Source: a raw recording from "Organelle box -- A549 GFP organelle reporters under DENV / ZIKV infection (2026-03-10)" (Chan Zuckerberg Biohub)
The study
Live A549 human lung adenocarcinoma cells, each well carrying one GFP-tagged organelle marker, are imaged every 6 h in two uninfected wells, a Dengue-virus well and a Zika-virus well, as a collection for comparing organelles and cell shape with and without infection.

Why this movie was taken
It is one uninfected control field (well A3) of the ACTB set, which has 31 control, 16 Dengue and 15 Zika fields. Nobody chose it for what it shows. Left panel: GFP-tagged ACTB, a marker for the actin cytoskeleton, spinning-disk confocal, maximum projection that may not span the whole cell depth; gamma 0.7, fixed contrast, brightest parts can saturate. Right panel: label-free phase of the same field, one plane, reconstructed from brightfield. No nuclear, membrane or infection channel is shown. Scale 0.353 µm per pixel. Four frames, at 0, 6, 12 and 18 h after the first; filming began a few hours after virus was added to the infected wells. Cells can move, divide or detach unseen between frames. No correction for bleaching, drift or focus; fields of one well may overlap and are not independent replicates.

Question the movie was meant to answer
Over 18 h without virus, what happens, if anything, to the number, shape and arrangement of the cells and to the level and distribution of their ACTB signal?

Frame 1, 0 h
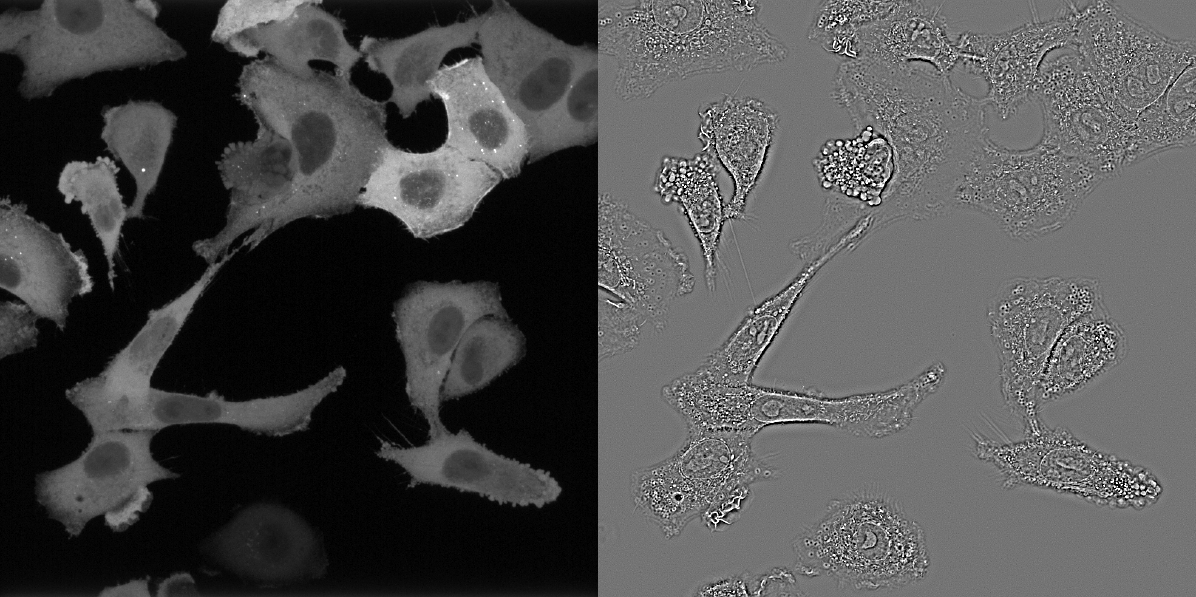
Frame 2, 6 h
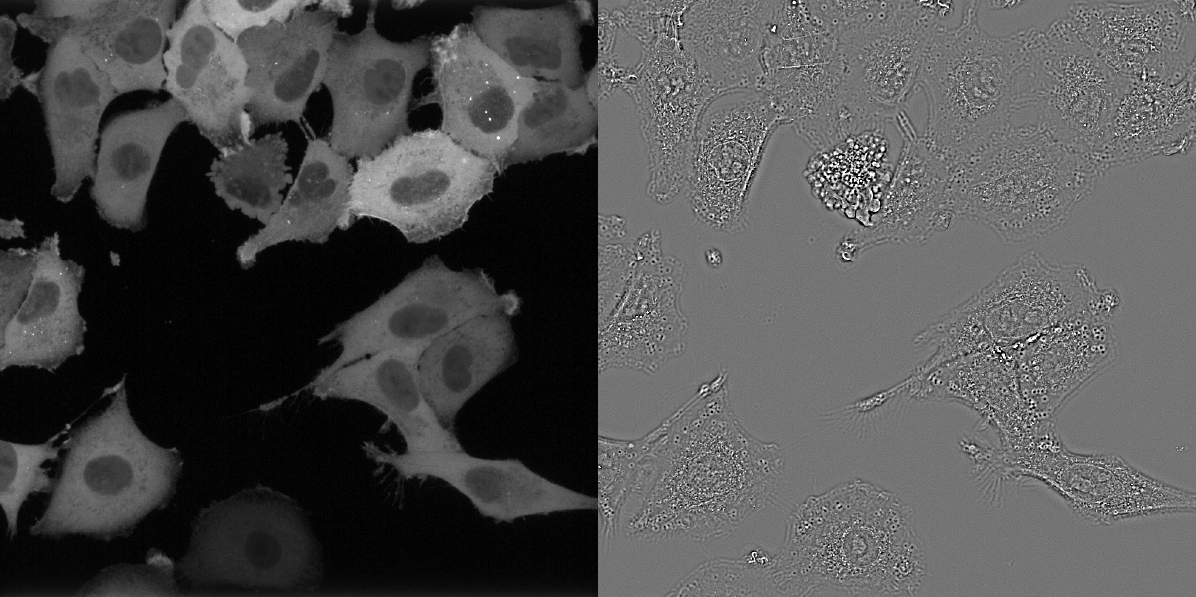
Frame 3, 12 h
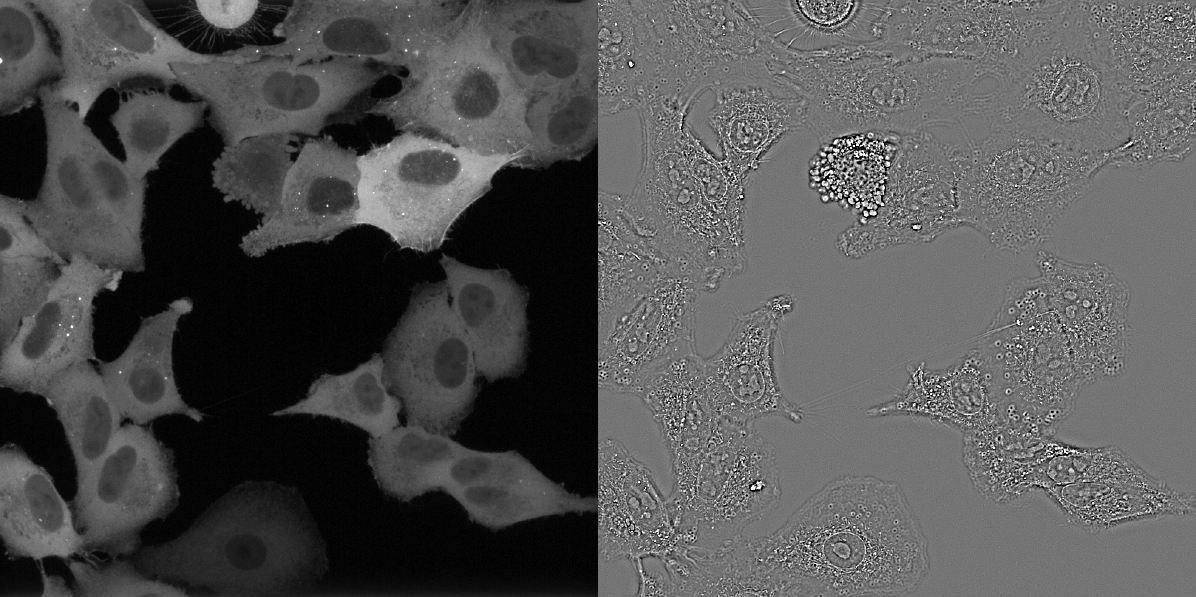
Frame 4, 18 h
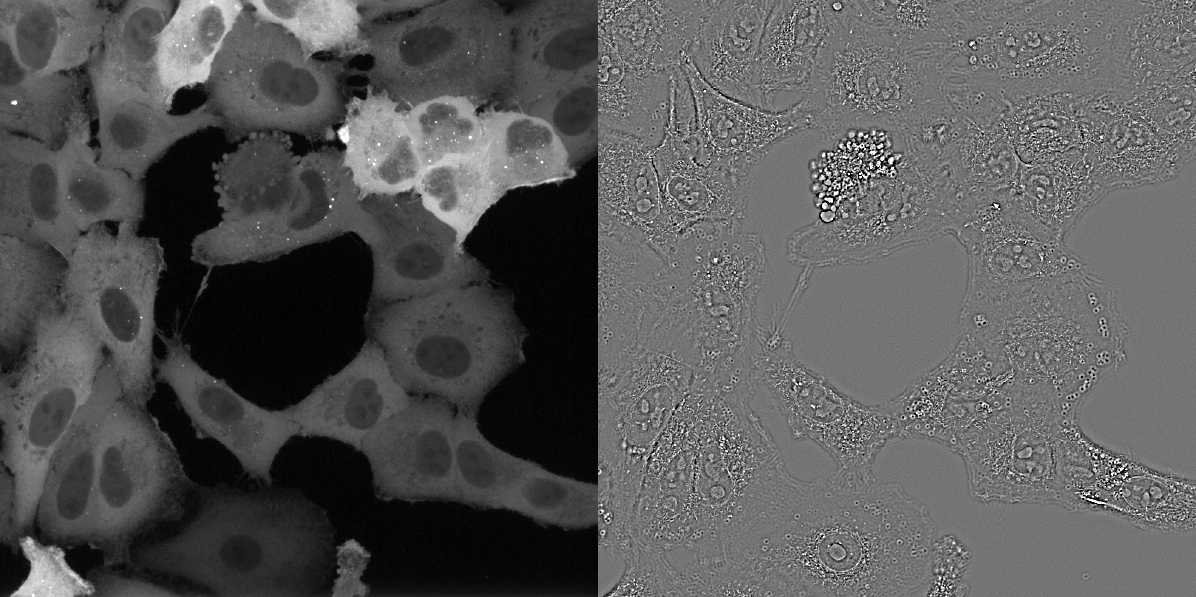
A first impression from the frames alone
A blebbed cell stays attached for 18 h, and its neighbour ends with a crescent nucleus curved toward it. Frames: a cell with blebs around most of its margin, strong phase contrast and lower ACTB than many neighbours is present at every time point. At 18 h the adjoining nucleus is a crescent whose hollow faces it, and a row of blebs lies over or against that neighbour's cytoplasm, although other blebs still face open space. Established knowledge: individual blebs normally retract within minutes, so blebbing seen in four frames implies repeated renewal or loss of normal cortex repair. A crescent host nucleus is one feature of cell-in-cell structures. Inference: possible readings are partial or stalled engulfment, sustained high contractility in a poorly adherent cell, slow non-apoptotic injury, or simple overlap. No vacuole is clear, and the neighbour may not be the same cell throughout.

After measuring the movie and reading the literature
A blistered cell persists beside a crescent nucleus
In one field of uninfected lung cancer cells, one cell covered in small surface blisters is still attached after 18 hours, and in the last picture it overlaps a neighbour with a crescent nucleus, but flat images cannot tell swallowing from simple overlap.

Enclosure, viability and bleb cycling cannot be tested in this record: it has no z-stack, dye or minute-scale frames. What follows rests on one cell.

One attached cell with dozens of surface blebs stands at the lower edge of the upper island in 4 of 4 frames. Its place, textured area and dim ACTB hold over 18 h. Its surface pattern is new in every frame: successive frames match no better than a mirrored null (0.18-0.21 against 0.19-0.21), while a rotated, noisy copy is recognised at 0.79. This argues against rigid remains. Single blebs last seconds to minutes, so renewal is likely, but is inferred; blebbing could also stop and restart.

At 18 h only, the adjoining nucleus is a crescent with its hollow toward this cell: solidity 0.735, the most concave genuine nucleus in six movies. Two facts weaken the link. Kidney nuclei occur in 8 nucleus-frames of another field of this well without any blebbed neighbour, though less extreme, 0.80-0.88. And the neighbour cannot be tracked: its place holds a pear-shaped, bilobed, oval, then crescent nucleus.

The pixels add a change the first reader did not report. The dim nucleus-like body lies under rough phase texture in frames 1-3 (SD 60-65) and flat texture at 18 h (28-37), while other cells keep theirs, so field focus is not the reason. Either the neighbour has spread over this part, the body has slid beneath it, or the body is a second nucleus of the neighbour. The maximum projection superimposes layers and could by itself make overlap look like nestling, or put a bleb row 'inside' a cell; the single phase plane could flatten a part lying above or below it. Neither artefact creates the crescent outline or the four-frame persistence.

Best reading: a living, poorly spread, blebbing cell overlapping a neighbour with a bent nucleus, about 60%. Early or stalled entry, 15%; a binucleate neighbour, 15%; slow injury, 10%. Entry has support from adherent A431 and MCF7, where a flat host protrusion closes over the invader and the host nucleus becomes a crescent, but here there is no vacuole or full rim.

The pairing is absent from 5 of 5 other movies. Two comparable blebbed cells did not persist: one is replaced by a spread cell by 6 h, one appears only at 18 h. No paper comes with the record. Rare spontaneous blebbing (0-5% in HT1080) and crescent host nuclei are in print, so this is one new case of known kinds. The archive's z-stack at 18 h would decide it.

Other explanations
1. Early or stalled cell-in-cell entry (about 15%). For: crescent nucleus around the dim body; its bleb texture disappears, as under a flat covering sheet; invading cells bleb and adherent hosts extend a flat protrusion. Against: 1 of 4 frames; much of the margin in open space; no complete rim or vacuole; inner cells in adherent cultures are described as rounded and compact. Enclosure is untestable here: GFP cannot decide because the neighbour's own nucleus is equally dim under its cytoplasm (48 against 45).
2. The dim body at 18 h is a second nucleus of the neighbour, partly under the blebbed cell (about 15%). For: phase SD at its centre 26 and grey 45, like the crescent's 22 and 48; it alone has flat texture; binucleate cells are common here. Against: no other nucleus is visible in the blebbed cell at 18 h; its ACTB ratio to the blebbed cytoplasm (0.47) lies within frames 1-3 (0.44, 0.37, 0.62), which is weak evidence. If true, the reported nestling is largely a superposition.
3. Slow injury or a dying cell (about 10%). For: dim ACTB, strong phase contrast, no re-spreading. Against: pattern changes, ACTB and textured area kept. No dye, so not excluded.
4. Duplicated frames, bleaching or field-wide focus: excluded for persistence and for the flat zone.

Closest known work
Nearest: PMC5624876 (opened, passages read): entosis in adherent A431 and MCF7 at a steady 1.5-2%; outer nucleus crescent-shaped and pushed to the periphery; the invading cell deforms the host, a cavity forms beneath it, a flat host protrusion closes over it. Same: adherent carcinoma cells, crescent nucleus, possible partial cover. Differs: enclosure proven by electron microscopy, not A549, inner cell round; the passages read describe no 18 h blebbing cell outside. Left as new: one A549 cell that blebs in four frames over 18 h beside a crescent nucleus, without proven enclosure.
PMC4091095 (opened, passages read): invading MCF10A cells bleb extensively, 60-100 blebs, cycle about 2 min. Differs: non-adhesive surface, actin-rich rear.
PMC10778383 (opened, passages read): 0-5% of untreated, spread HT1080 cells bleb spontaneously. Differs: cell line, no 18 h follow-up in the passages read.
PMC6414319 (opened, passages read): dynamic blebs of poorly attached stem cells retract in about 22 s, apoptotic ones in about 64 s. Differs: freshly plated cells, minutes to hours.
PMC5505699 (opened, passages read): mitosis-driven entosis in adherent cells; A549 not found in the passages read.
PMC10907354 and PMC7563411 (not opened, search openings only): crescent outer nucleus and large vacuole define entotic figures.

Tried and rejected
Local phase SD above 24 as a detector of blebbed cells merges normal cells. SD above 52 also finds mitotic and thick cells, so it was used for this cell only; blebbed cells in other movies were found by eye. First nucleus segmentation included gaps and clefts; its percentiles were discarded. The half-level version was checked on a 40-image montage and still contains gaps and merged nuclei, so concave nuclei were counted by eye. A check failed on a software attribute. GFP brightness as a test of enclosure was rejected. My first draft said 'at least 8' concave nuclei; several are the same nucleus in successive frames, so this is now 8 nucleus-frames. It also listed ZIKV_3 frames 2 and 4 as if one cell; a check shows they are not traceable as one.

